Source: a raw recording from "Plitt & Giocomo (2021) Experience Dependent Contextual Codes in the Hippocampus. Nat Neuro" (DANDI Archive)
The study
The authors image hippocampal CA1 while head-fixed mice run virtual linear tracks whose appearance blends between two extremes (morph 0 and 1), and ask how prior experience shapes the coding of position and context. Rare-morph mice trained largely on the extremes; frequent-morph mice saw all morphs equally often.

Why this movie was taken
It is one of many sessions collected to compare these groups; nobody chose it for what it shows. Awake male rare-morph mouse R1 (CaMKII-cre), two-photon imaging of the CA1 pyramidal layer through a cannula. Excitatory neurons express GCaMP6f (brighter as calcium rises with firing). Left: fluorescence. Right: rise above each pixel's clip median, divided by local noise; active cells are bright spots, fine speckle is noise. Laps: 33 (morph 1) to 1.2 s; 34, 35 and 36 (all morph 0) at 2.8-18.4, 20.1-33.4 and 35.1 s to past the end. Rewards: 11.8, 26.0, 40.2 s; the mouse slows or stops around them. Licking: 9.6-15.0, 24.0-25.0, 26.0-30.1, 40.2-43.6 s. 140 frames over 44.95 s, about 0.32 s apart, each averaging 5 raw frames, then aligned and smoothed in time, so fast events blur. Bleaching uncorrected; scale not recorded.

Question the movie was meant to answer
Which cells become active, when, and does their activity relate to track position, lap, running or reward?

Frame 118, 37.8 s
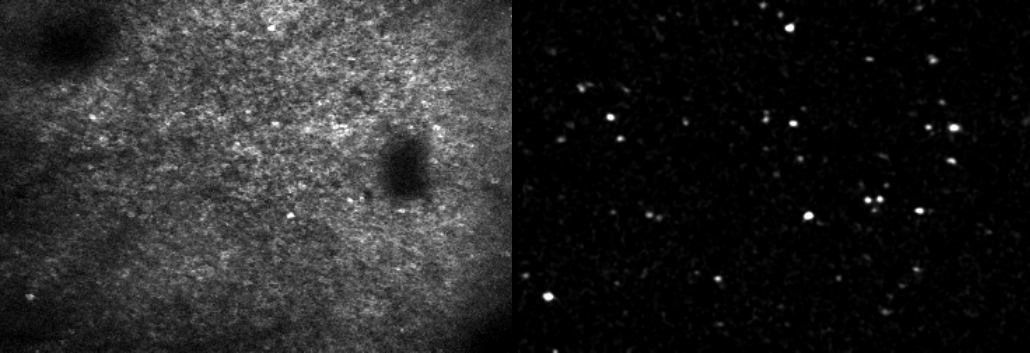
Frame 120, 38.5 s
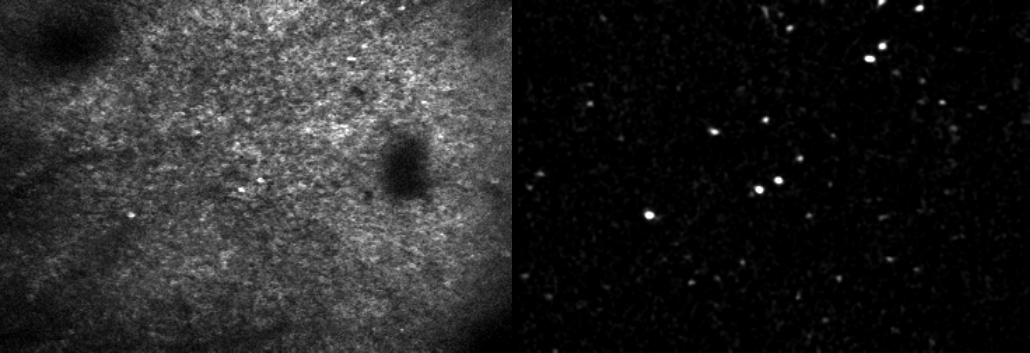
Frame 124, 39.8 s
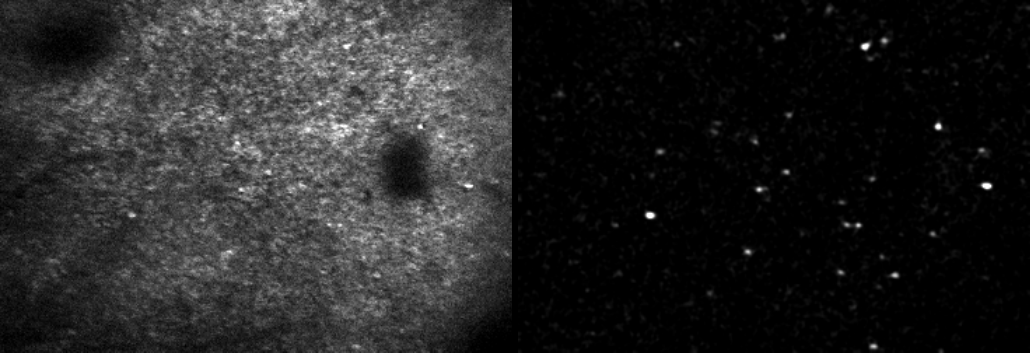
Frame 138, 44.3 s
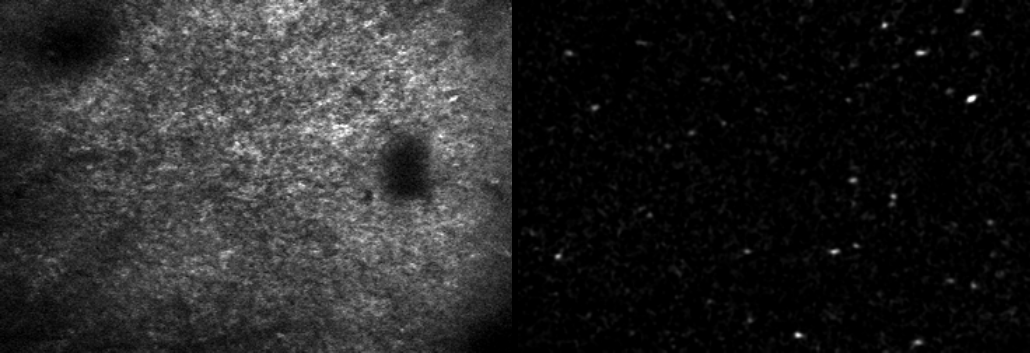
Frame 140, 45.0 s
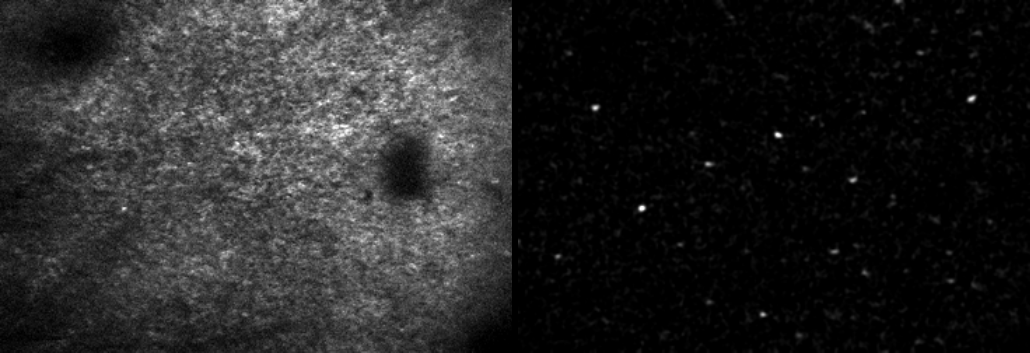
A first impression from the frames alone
Cells active early in reward consumption return together as licking ends. Frames: at 41.1 s about a dozen cells are visible. By 42.4 s most are dark or faint. At 43.7 s at least three of the faded cells (two far from the vessel, one low in the field) reappear at the same places, beside the cell above the vessel that stayed bright. A distant cell that fired on the approach (38.5-39.8 s) also returns. The notes describe emptying and persistence, not this partial reinstatement. The mouse is at almost the same position, so place firing may stop in immobility and resume when the mouse prepares to move; awake reactivation is another possibility. Inference only, from a few cells.

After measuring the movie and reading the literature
A few neurons re-fire as running resumes
At one reward stop, three to five of about a dozen hippocampal cells active as a mouse moved off had also fired as it arrived and then dimmed while it stood and drank; a similar return was seen at some reward stops but not most.

Two things count against a simple reading, so they come first. The cells that return at the lap 36 reward stop were silent at that position on the two previous laps of the same nominal track, so their place tuning cannot be shown here. And the effect is not a rule: 6 of 10 reward stops examined do not show it.

The observation itself holds. Five of twelve cells active as the mouse left had been active as it arrived and had dimmed between, ten times the chance count. Three of them fell fully to baseline; the reader's low cell is marginal. Raw fluorescence shows the same rises. The returns spread over about 1.3 s. The projection and averaging used here could blur timing and hide brief events, and the median baseline and fixed contrast set which dim cells look dark. They cannot make a dip of 2 to 7 frames followed by a rise, because smoothing reaches only one frame each side, and static bright spots did not rise with the cells. A 45 s excerpt does limit what can be said: the clip ends about a second after the return.

Why do they return? Lap 35 is the informative stop. Its departure pattern best matches, out of 99 windows, the moments of lap 34 when the moving mouse crossed about the same stretch (r = 0.53), more than it matches its own arrival (0.35). That is what place-linked firing, reduced by immobility and restored by movement, would give, though only two of its five returning cells clearly fired there before. I extend this to lap 36 by inference, at about even odds. An early return by one cell and a rise before licking ended leave awake reactivation or arousal open; neither can be tested without field potential, pupil or finer wheel data.

Lap 36 also differs from its neighbours. It begins in the usual pattern, then from 36.5 s matches no moment of laps 34 or 35 above 0.17, with the imaging plane unchanged. It does not match the one morph 1 lap of another session in the same field, over the part of the track where that comparison works. A mislabelled lap or display change is not excluded, and this is one lap.

The nearest paper opened, PMC13400744, already reports CA1 place coding during immobility scaled by behavioural state. What remains new is one example of arrival cells returning at departure, on an unusual lap. The source paper could not be opened. The full recording would show whether lap 36's pattern recurs.

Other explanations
1) Awake reactivation or ripple, about 20% for lap 36. For: (126,419) returns at 42.4-43.3 s while the position entry still reads 238 cm, and three cells peak in one frame. Against: returns spread over about 1.3 s and overlap departure. Cannot be tested without field potential.
2) Arousal, licking or reward-linked firing, about 20% for lap 36. For: the rise starts about 43.0 s, before the last lick (43.6 s); PMC13400744 reports in-field firing rising at state transitions in immobility. Against: these cells were silent at the lap 34 and 35 rewards, but lap 36 uses different cells throughout, so this is weak evidence.
3) Recently active, excitable cells simply fire again, about 7%: the overlap gradient fits nearness in time as well as place.
4) Chance or artefact, under 3%: checks.
For the lap 36 divergence: a wrong lap label or unrecorded display change, not excluded.

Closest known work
NEAREST, opened: PMC13400744, Nat Commun 2026. CA1 place cells in head-fixed mice keep encoding position during immobility at lower in-field rates (12.9 running, 3.8 Hz immobile), stronger in active than quiet immobility and driven by a subset of cells. Same: location-linked firing reduced in immobility and raised with state at one place. Differs: electrodes, brake-imposed stops, no arrival-departure comparison in the passages read. Left as new: only the example of arrival cells returning at departure, and its occurrence on a lap with an unusual population pattern.
PMC12229899 (opened): CA1 sequences relative to reward; excludes activity below 2 cm/s from spatial analyses.
PMC10706252 (opened): fields remapping between days or reward-expectation blocks; no mid-lap switch in the passages read.
PMC9065029 (opened): context coding despite drift; only a Methods passage returned.
PMC5758554 (not opened; listed): remapping review.
All ten searches were used; print coverage is partial.

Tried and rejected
Tissue shift, focus change, static somata: rejected. Chance overlap: rejected by four nulls. Stable morph 0 fields at 238 cm for the lap 36 cells: rejected. A general rule at reward stops: rejected, 6 of 10 negative. A single synchronous burst: rejected. Lap 36 in the morph 1 or 0.5 map: no match after registering the same mouse's other session (image correlation 0.89); wrong-offset controls are equally low, with the position limit stated under novel case. Reward cells: weakened, not excluded.

